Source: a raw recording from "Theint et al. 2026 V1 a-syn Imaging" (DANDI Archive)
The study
Thy1-jRGECO1a mice were injected in primary visual cortex (V1) with alpha-synuclein pre-formed fibrils, which seed aggregates like those of Lewy body dementias, or a control solution, then imaged awake through a cranial window over the following months.

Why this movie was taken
It is one of many recordings, from several mice and months, of spontaneous activity or responses to drifting gratings. Here mouse 329, awake and head-fixed, faces a black screen 3 months after injection; the file does not say which injection it had. Two-photon imaging, upper layers of V1, depth not given. Left: jRGECO1a fluorescence, which brightens when neurons and their processes fire; it does not report aggregates. Right: the same field as dF/F above each pixel's 30th percentile in this clip, 0% (black) to +80% (white); faint flickering grain is photon noise. Pixels 1.1 µm, each panel about 410 µm wide. The clip is a 59.6 s excerpt (raw frames 1015-1614 of 3000 at 10 Hz), four averaged per frame (0.4 s), so fast events are blurred. Frames are rigidly aligned and smoothed; motion in depth and bleaching are uncorrected. No stimulus times.

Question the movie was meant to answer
Which cells and processes are spontaneously active without a patterned visual stimulus, how often, and how strongly?

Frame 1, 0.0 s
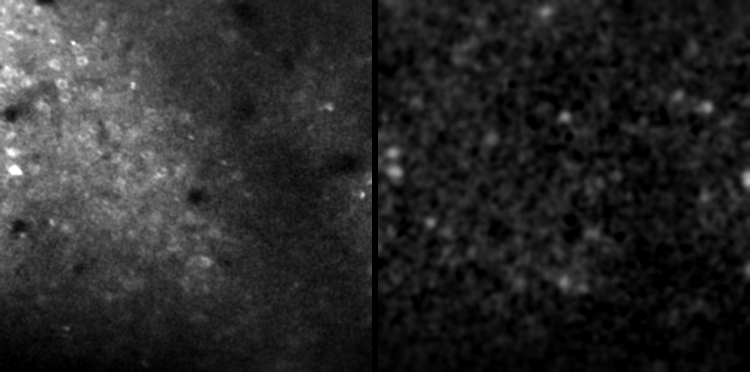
The tissue is upper-layer visual cortex of an awake mouse, where excitatory pyramidal neurons, the main cells in which Thy1 drives jRGECO1a, fire into a dense mesh of dendrites and axons. Each spike opens voltage-gated calcium channels, calcium binds the sensor, and fluorescence rises quickly. In Thy1-jRGECO1a visual cortex it then halves in roughly 0.11–0.18 s [PMC6181368], so little of a transient should survive more than a frame or two unless the cell keeps spiking. With only a black screen in view, firing should come mainly from recurrent cortical input, thalamic drive and arousal. The recording asks which cells still fire and how strongly, because in other work alpha-synuclein seeds raised spontaneous activity and synchrony in cortical layer 2/3 [PMC8643497]; whether this mouse received them is unknown.

At this moment activity is sparse. Two neighbours about 20 µm apart at the field's edge are well above their own baselines, and the lower one is also among the brightest cells in raw fluorescence. A few other isolated spots, probably somata or processes, are modestly raised, while most tissue stays near baseline. Some resting cells appear as rings, consistent with sensor kept out of the nucleus by its export signal [PMC6181368]. Round dark gaps are probably blood vessels, which carry no sensor. The dim side may reflect shading or poorer expression, so its quiet cannot yet be read as neuronal silence.

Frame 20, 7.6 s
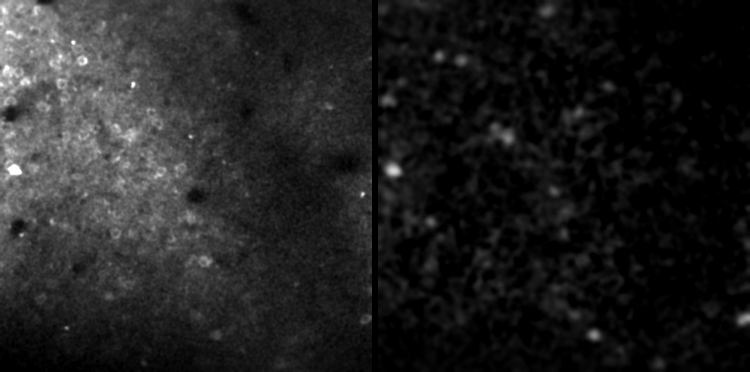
Firing passes among scattered neurons rather than staying with one group. The lower edge neuron fades after the opening, is near baseline by 4.0 s, then fires strongly again at 7.6 s without its neighbour, so the two are not locked together. A ring-shaped neuron in the well-labelled region is slightly raised at 1.2 s beside a brighter neighbour, moderately raised at 4.0 s, very bright at 5.2 and 6.4 s, and mostly recovered by 7.6 s. Elevation that outlasts the sensor's decay suggests repeated spikes or bursts feeding calcium into the soma. Other cells, such as one near the central vessel at 4.0 s, appear only briefly.

The mesh between somata also brightens at 5.2–6.4 s, with thin processes showing, then drops by 7.6 s. This could be shared synaptic input, perhaps from a shift in arousal, but a small movement in depth could mimic it, particularly as the dim side darkens broadly at 7.6 s.

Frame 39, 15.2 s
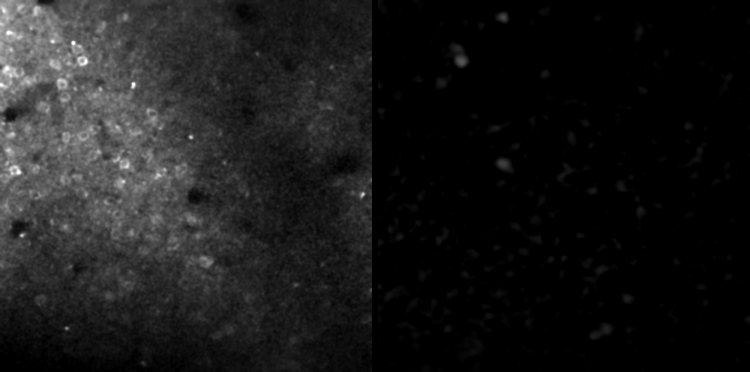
The cortex passes through a lull, a brief surge and another lull, with different neurons carrying each phase. The strongly labelled edge neuron falls near baseline by 8.8 s, fires again at 10.0 s while nearly everything else is at baseline, and gives a smaller second transient at 11.2 s before fading. Its repeated transients look like intermittent bursting that does not need a field-wide surge.

From 12.4 s the mesh brightens across much of the field and several scattered cells rise with it. A two-lobed source beyond the central vessel, probably two adjoining cells, is strongest at 12.8–13.2 s and gone by 14.0 s. The ring-shaped neuron of the earlier interval, in the upper well-labelled region, overlaps with it: it is very bright at 13.2–13.6 s, dips slightly at 14.0 s and is again very bright at 14.4–14.8 s. A raised state of more than 2 s, in a sensor that clears in a fraction of a second, needs renewed spiking. A cell at the upper edge flares with it at 14.8 s, and both are nearly quiet by 15.2 s.

Shared input or arousal could recruit such changing subsets. Depth movement could add to the field-wide swings, but explains the staggered cell peaks less well. The two-lobed source also shows that the dimmer tissue is not silent.

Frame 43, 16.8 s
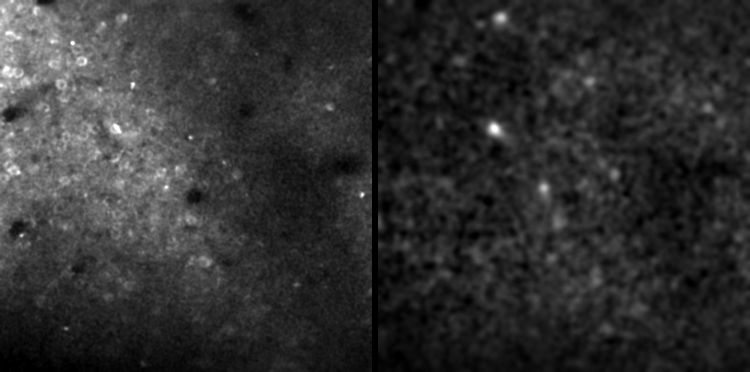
The cortex falls into a deep lull, about as quiet as the one near 10 s, then swings within about 0.8 s into a new field-wide rise. The ring-shaped neuron and its modestly raised neighbours decay to baseline by 16.0 s, as expected once firing stops and calcium is cleared. The mesh lifts at 16.4 s with no strongly active soma, though a small dim neuron beside a dark gap in the well-labelled region is already brightening. By 16.8 s that neuron is very bright, with a short process lit beside it, probably a proximal dendrite. A cell at the upper edge, raised at 14.8 s and then quiet, brightens again, and a compact source near the central vessel also appears.

Mesh before somata fits shared synaptic input or arousal recruiting a few cells past threshold. The neuron's resting outline and the dark gap beside it hold their places through the rise, and small static puncta, which ignore calcium, neither brighten nor dim. Both argue against a depth shift or a change in illumination, so the rise is probably real activity. The compact source has no resting outline, so it may be a process or a dim cell made visible by its calcium.

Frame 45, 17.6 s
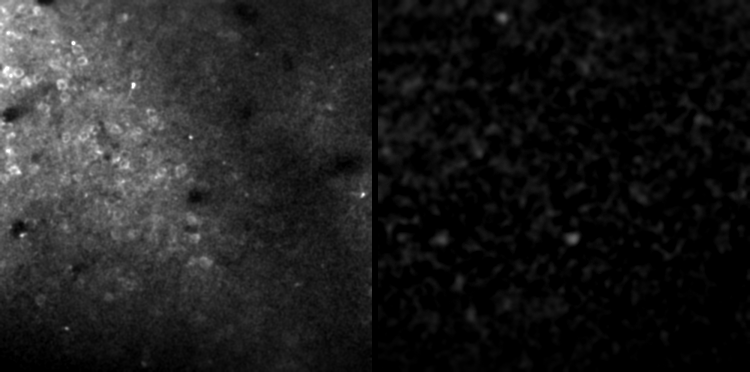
The surge ends as fast as this sensor allows once firing stops. The bright neuron in the well-labelled region is still very strong at 17.2 s and near baseline by 17.6 s, with roughly a sixth of its signal left, and the mesh drops across the field in the same step. With a half-decay of about 0.11–0.18 s in Thy1-jRGECO1a mice [PMC6181368], one 0.4 s step should remove most of a transient, so no movement is needed to explain the fall. The neuron returns to the same small resting ring beside the same dark gap it had before firing, which makes this a well-supported burst of about 0.8 s. The compact source near the central vessel fades with it; having no resting outline, it stays less certain.

The upper-edge cell dims more gradually, which suggests that it fired a little longer rather than that its clearance is slower. A cell below the central vessel is moderately raised at 17.6 s as the others fall, so it may be firing alone.

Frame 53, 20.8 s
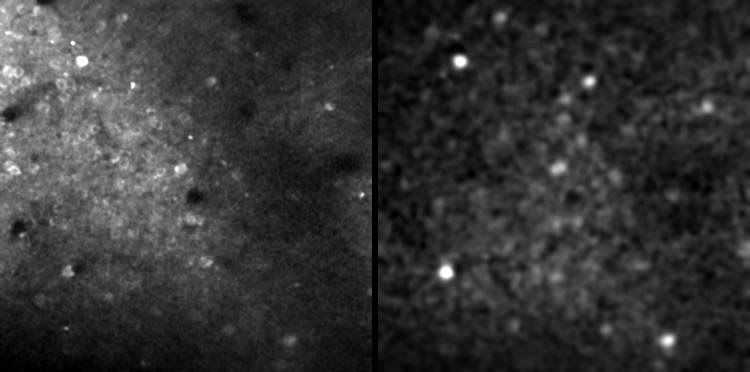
The cortex passes through a small surge, a deep lull and then a larger recruitment of scattered neurons. The cell below the central vessel is still raised at 18.0 s, when almost everything else is at baseline, which strengthens the case that it fired alone. One cell in the dimmer tissue is faintly raised at 18.4 s, before the mesh, and very bright as the mesh rises at 18.8 s; it has mostly faded by 19.2 s. At 20.0 s mesh and somata are as silent as at any point so far.

The lull breaks in one step: the same dimmer-tissue cell is bright again at 20.4 s, as in repeated bursting. A second cell, beside a small dark gap in the lower tissue, also lights at 20.4 s along with a thin process, probably a dendrite or axon. By 20.8 s the ring neuron that burst near 6 and 13–15 s has gone from a resting ring to a very bright spot. Because it was already in focus, a strong burst is the likeliest cause. A cell far below the vessel joins too, without a clear resting outline, so it is less certain. Shared input or arousal would explain why so many recover from silence together.

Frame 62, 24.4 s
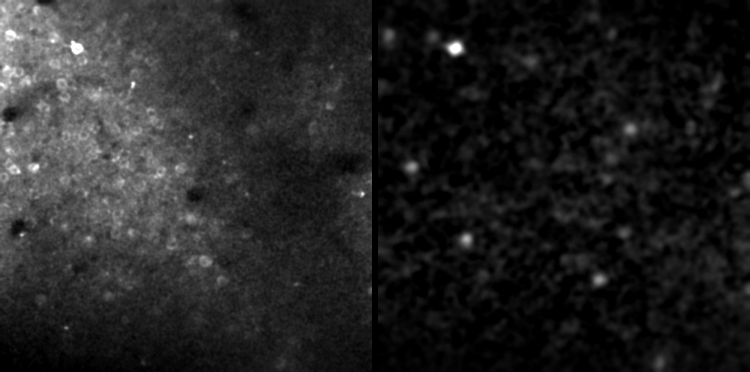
The cortex moves from a field-wide rise into a lull in which only a few neurons fire. The mesh peaks at 21.6–22.0 s, but rings blur and bright-dark pairs border some cells and the leftmost vessel, so tissue displacement probably contributes. The ring beside that vessel, bright at 22.4 s, is therefore an uncertain activation.

Rings are sharp again by 23.2 s, making the later events more convincing. A neuron near the well-labelled edge is modestly raised at 23.2 s, very bright at 24.0 s and much dimmer at 24.4 s, as expected from a short burst followed by calcium clearance. Another neuron, about 15 µm from the ring that peaked at 20.8 s, is intense at 24.0 s with a thin process lit, probably a dendrite carrying calcium from back-propagating spikes or synaptic input. It stays bright at 24.4 s while the mesh falls to near baseline, so strong single-cell firing does not require a population surge.

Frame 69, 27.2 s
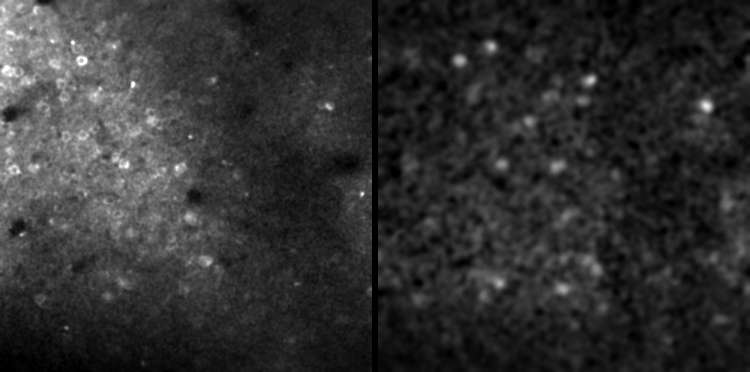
The cortex passes through a brief recruitment, another lull, and then a broader surge. The neuron that was intense at 24.4 s is only faintly raised by 24.8 s, with a ring still in its place, so its firing probably stopped. At 25.2 s a different scattered set peaks, including a cell at the labelled side's edge. Nearly all of it is gone by 25.6 s, consistent with rapid calcium clearance, while the mesh drops.

At 26.4 s only one cell is faintly raised, the one beside the small dark gap that burst at 20.4 s; it brightens as the mesh and many somata rise at 26.8 s, then fades by 27.2 s, so it led this surge. The dimmer-tissue cell that burst at 18.8 and 20.4 s peaks at 26.8 s and wanes as another farther out strengthens. The ring neuron that peaked at 20.8 s becomes bright at 27.2 s.

The same cells returning in a new order under a shared rise fits common input or arousal acting on excitable neurons. The resting rings stay fairly sharp, so depth movement is a weaker explanation.

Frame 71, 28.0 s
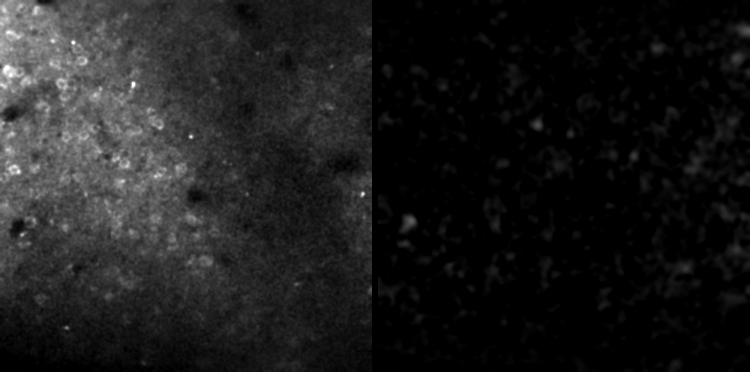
The surge collapses into another lull, and its cells leave at different speeds. The ring neuron that was bright at 27.2 s and the cell far out in the dimmer tissue both weaken by 27.6 s and reach near baseline by 28.0 s. This stepwise fall fits firing that tails off while pumps and exchangers clear calcium, and the first cell's resting ring remains in place.

One neuron in the lower part of the well-labelled region is out of step: it is only modestly raised at 26.8–27.2 s, very bright at 27.6 s as the mesh falls, and mostly gone at 28.0 s with a faint residue. About a fifth of its peak remains after 0.4 s, which matches clearance by this fast sensor, so a brief late burst is the simplest reading.

A ring beside the lower-left vessel brightens moderately at 27.6–28.0 s as everything else falls. Its outline is faintly present before, and the vessel and the bright punctum beside it do not move, so weak firing of a dimly labelled cell is more likely than refocusing. The quiet is therefore probably a real drop in activity.

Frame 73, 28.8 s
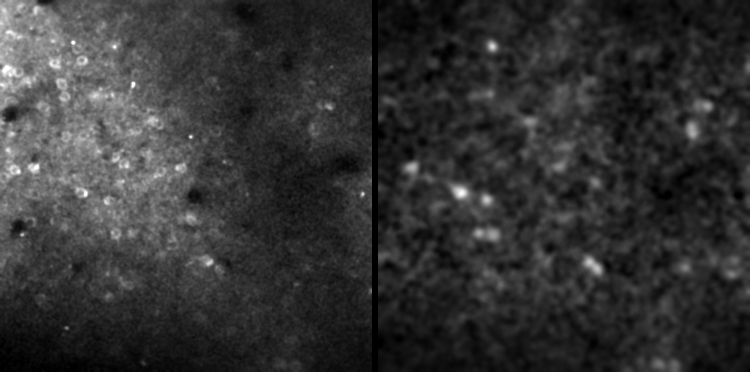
The cortex leaves the lull in two steps: one neuron fires almost alone, then a field-wide rise brings in a different scattered set. At 28.4 s a neuron above the central vessel, at the well-labelled region's edge, is bright while most tissue stays near baseline. By 28.8 s it has dropped to a faint ring only slightly above its surroundings, consistent with a short burst and calcium clearance.

By 28.8 s the mesh brightens and several somata light up, including a cluster in the lower well-labelled region, a pair below the central vessel and two cells in dimmer tissue. The brightest has a thin process running toward a raised neighbour, probably a dendrite carrying calcium.

Shared input or arousal could recruit them together. Several of the cluster's rings were barely visible at 28.0 s, but dimly labelled cells are expected to emerge when calcium brightens their sensor. Static puncta keep their brightness through the step, so a depth shift is not needed to explain the recruitment. The cell pair, already visible during the lull, remains the most certain activation.

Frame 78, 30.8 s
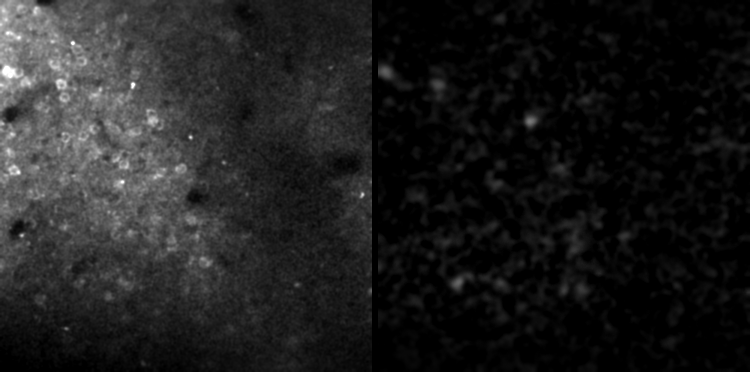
The cortex drains from the 28.8 s rise, passes activity to new scattered neurons, and drops into another lull. The pair below the central vessel dims through 29.2 s and is nearly back to its surroundings by 29.6 s with its resting shape still in focus, so calcium clearance is credible. The cluster in the lower well-labelled region fades too. One neuron at that region's far side, already raised at 28.8 s, is very bright at 29.2 s; by 29.6 s about a quarter of its signal remains over a still-visible soma, as a short burst in this sensor should leave.

The best-supported burst comes from an in-focus neuron above the central vessel. It strengthens from 29.6 s, peaks at 30.4 s with a faint process nearby, perhaps a dendrite, and remains moderately raised at 30.8 s as the mesh darkens. A cell below the vessel in dimmer tissue builds over the same steps, peaks at 30.4 s and falls to a faint residue by 30.8 s. The two rise together but one ends sooner, so their firing stops at different times even if shared input started it.

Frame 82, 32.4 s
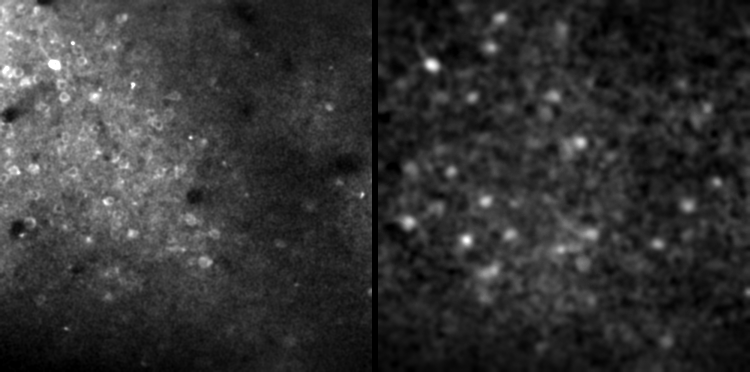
The cortex finishes one burst, settles into a near-silent lull, then enters one of the widest recruitments so far. The ring neuron above the central vessel dims through 31.2 s and is near baseline by 31.6 s with its outline still present, as expected when spiking stops and calcium is cleared.

The mesh lifts at 32.0 s with few active somata, then many scattered cells light together at 32.4 s, including several in the dimmer tissue. This order would fit shared synaptic input or arousal pushing neurons past threshold. One cell above the central vessel is already raised at 32.0 s and bright at 32.4 s, so firing is more plausible there. The ring beside the lower-left vessel follows the same course, rising at 32.0 s and peaking at 32.4 s around a vessel that stays put. A very strong cell in the well-labelled region has a thin process attached, probably a calcium-filled dendrite, and was a resting ring just before.

Other rings emerge only at 32.4 s. Dim cells become visible when they fire, and static puncta stay about as bright as usual, so most of the recruitment is probably real, though the tissue's fine structure matches slightly less well and a small displacement cannot be excluded.

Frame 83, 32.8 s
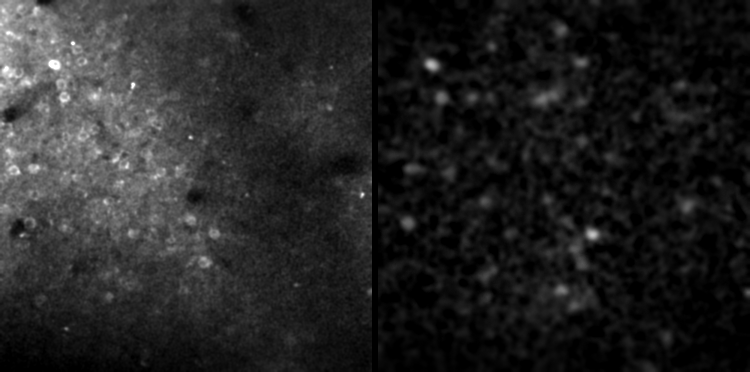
The surge collapses within one 0.4 s step, leaving a few neurons to carry the activity. The mesh falls to near baseline and most of the cells recruited at 32.4 s dim, but the strong neuron in the well-labelled region stays bright. Its soma now shows a ring and its attached process is no longer lit. Thin dendrites have more membrane per volume and usually clear calcium faster than somata, so this order is expected.

One neuron below the central vessel runs against the trend. It brightens slightly as its surroundings darken, and its ring is visible in both frames, so continued firing is plausible. A thin process leading toward it at 32.4 s has faded, but a link to that soma is unproven.

The ring beside the lower-left vessel remains in focus and falls to about half, as in a cell that stopped firing a little later. The very bright compact spot in the lower well-labelled region loses almost all its signal, leaving a little over a tenth. That is still within what this sensor clears in 0.4 s, and the spot had no resting outline to lose, so the collapse probably reflects cells that stopped firing together rather than a depth shift.

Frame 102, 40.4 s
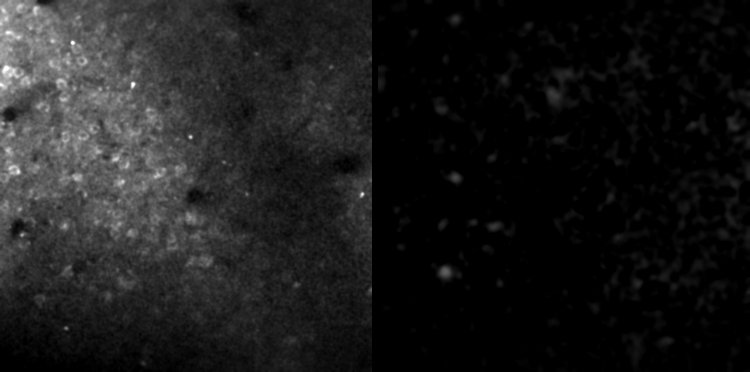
The cortex keeps alternating between weak field-wide rises and near-silence, with each rise carried by a different scattered set of neurons. The strong neuron of 32.8 s has faded by 33.6 s, and at 34.0 s, when the mesh is broadly raised, the upper ring neuron about 30 µm away is bright instead. By 35.2 s nearly every soma and process is at or below baseline while resting rings remain sharp, so reduced firing is the likeliest cause.

The silence breaks sharply at 36.0 s. The mesh jumps, and the upper ring neuron becomes intense together with a neuron in the lower well-labelled region and the cell above the central vessel that fired at 32.4 s. They fall over the next two steps. Separate neurons light at 36.8–37.2 s, then an adjoining pair in the lower tissue at 38.0 s, fitting sparse recruitment by changing recurrent input or arousal.

At 39.2 s the ring beside the lower-left vessel stands out almost alone. It goes from dark at 38.8 s to bright for two frames and is nearly dark again at 40.0 s, while the vessel and a punctum next to it do not move. This is a burst in a dimly labelled cell rather than refocusing, and it needed no field-wide rise. By 40.4 s only a few cells stay modestly raised over a quiet mesh.

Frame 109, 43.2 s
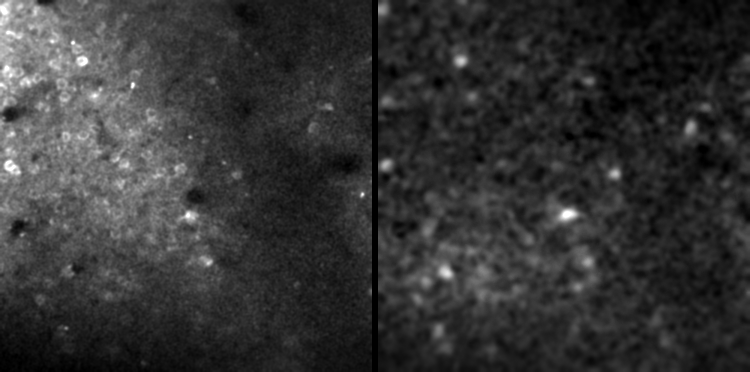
The cortex runs through two mesh rises separated by a near-silent moment at 42.4 s, and this time some of the same neurons return. The cell just below the central vessel is strong at 40.8 s, dims to a faint ring by 41.2 s, is at baseline at 42.4 s, then starts again at 42.8 s and becomes the brightest source at 43.2 s. Its body stays visible in the lull, so repeated bursting is likelier than refocusing. The cell in the dimmer tissue that burst at 18.8, 20.4 and 26.8 s likewise peaks at 41.2 and 42.8 s. Shared input or arousal may repeatedly push the same excitable cells past threshold.

The cell beside the small dark gap in the lower tissue, active at 20.4 s, shows the same pattern: it builds from 40.4 s to a peak at 41.2 s, drops by 41.6 s, is silent at 42.0–42.4 s and is strong again by 43.2 s. The gap stays in place throughout, so these are two bursts.

Others join only the second rise. The upper ring neuron brightens at 42.8 s and persists, while one above the vessel fires at 42.8 s and fades by 43.2 s, leaving its ring.

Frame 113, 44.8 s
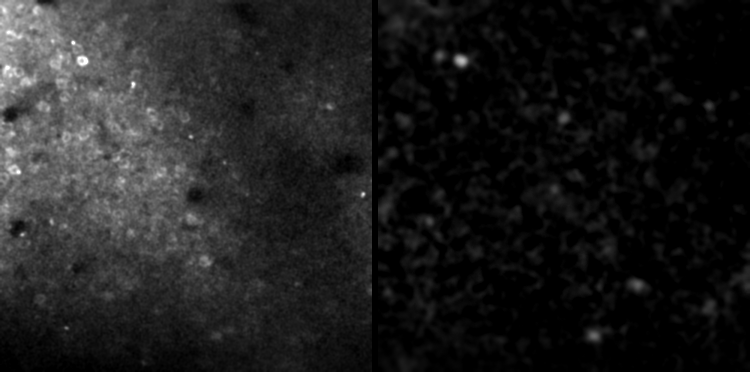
The cortex drains from the second mesh rise into another lull, while one neuron keeps firing through the decline. The upper ring neuron stays at or above the top of the scale from 43.6 to 44.4 s and is still clearly raised at 44.8 s. Elevation lasting about 2 s, in a sensor that halves in a fraction of that, needs repeated spikes or bursts, and because its soma stays in place throughout, this is one of the better-supported bursts in the clip. Its late dimming fits calcium clearance.

The cell below the central vessel takes the opposite course: it is past its peak at 43.6 s and nears its surroundings by 44.4 s with its outline still visible, so its repeat burst has probably ended. Cells at the upper and side edges flare at 43.6 s and one far in the dimmer tissue at 44.0 s; all fade over later frames.

The cell beside the small dark gap is strong through 43.6 s, then falls by 44.0 s and is silent at 44.8 s while the gap stays where it was, so its second burst has ended too. Static puncta are somewhat dimmer at 44.0 s, so slight displacement may accompany the high phase. The mesh then drops sharply at 44.8 s, leaving two cells in the lower tissue modestly raised.

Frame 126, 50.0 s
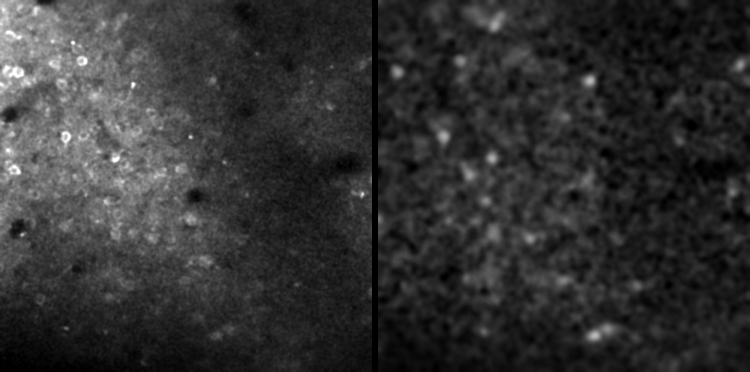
The cortex drains through a weak mesh rise into a deep, unusually long quiet, then recruits widely again by 50.0 s. The upper ring neuron does not simply dim: after 44.8 s it bursts again at 45.2 s, decays to near its surroundings by 46.0 s, and bursts once more at 46.8 s before falling to a faint residue at 47.2 s. It thus stays intermittently excited for about 4 s, long after the surge that first recruited it. From 48.0 to 48.8 s nearly all somata and mesh are at or below baseline, about as low as near 10 and 20 s. Many resting rings remain sharp and static puncta do not dim, so a change in illumination is unlikely and shared input has probably fallen.

The strongly labelled neuron at the field's edge, the one that fired alone at 10.0 s, is raised at 45.6–46.4 s, silent at 48.4 s and intense at 49.2 s while the mesh stays dark. Its bursts therefore do not need population drive, and it is near baseline by 49.6 s.

At 50.0 s the mesh and many scattered somata brighten, including two in-focus cells in the well-labelled region. The lower-tissue pair, strongly raised at 46.8 s, also returns, suggesting repeated recruitment.

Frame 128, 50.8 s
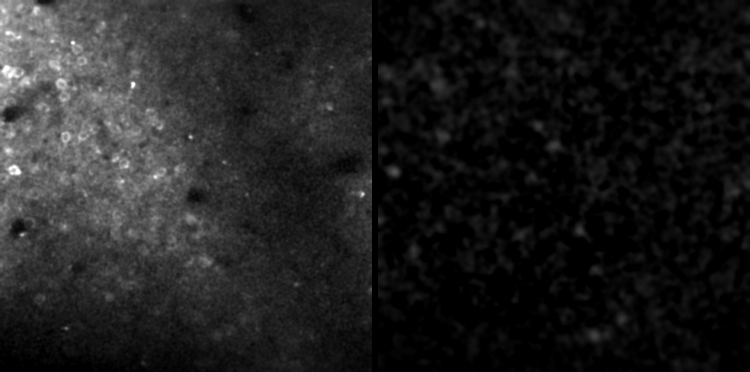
The cortex collapses from the wide rise into near-silence, but one neuron peaks on the way down. A ring neuron in the well-labelled region, already raised at 50.0 s, becomes intense at 50.4 s as the mesh falls. Its soma was in focus beforehand, so a burst is the likeliest cause, with spiking continuing after shared input had weakened.

By 50.8 s that neuron is only faintly raised and the same ring is back in the same place. About a fifth of its signal is left, as expected one step after firing stops in a sensor with a half-decay of 0.11–0.18 s [PMC6181368]. Two cells lower in this region, modestly raised at 50.4 s, fall by a similar factor in the same step. The landmarks hold their positions and brightness, so the drop is probably the end of firing across many cells rather than a depth shift.

The lower-tissue pair dims more gradually, leaving a faint residue, which suggests a few further spikes during the decline. The strongly labelled edge neuron is slightly raised at 50.8 s, too weakly to call a new burst.

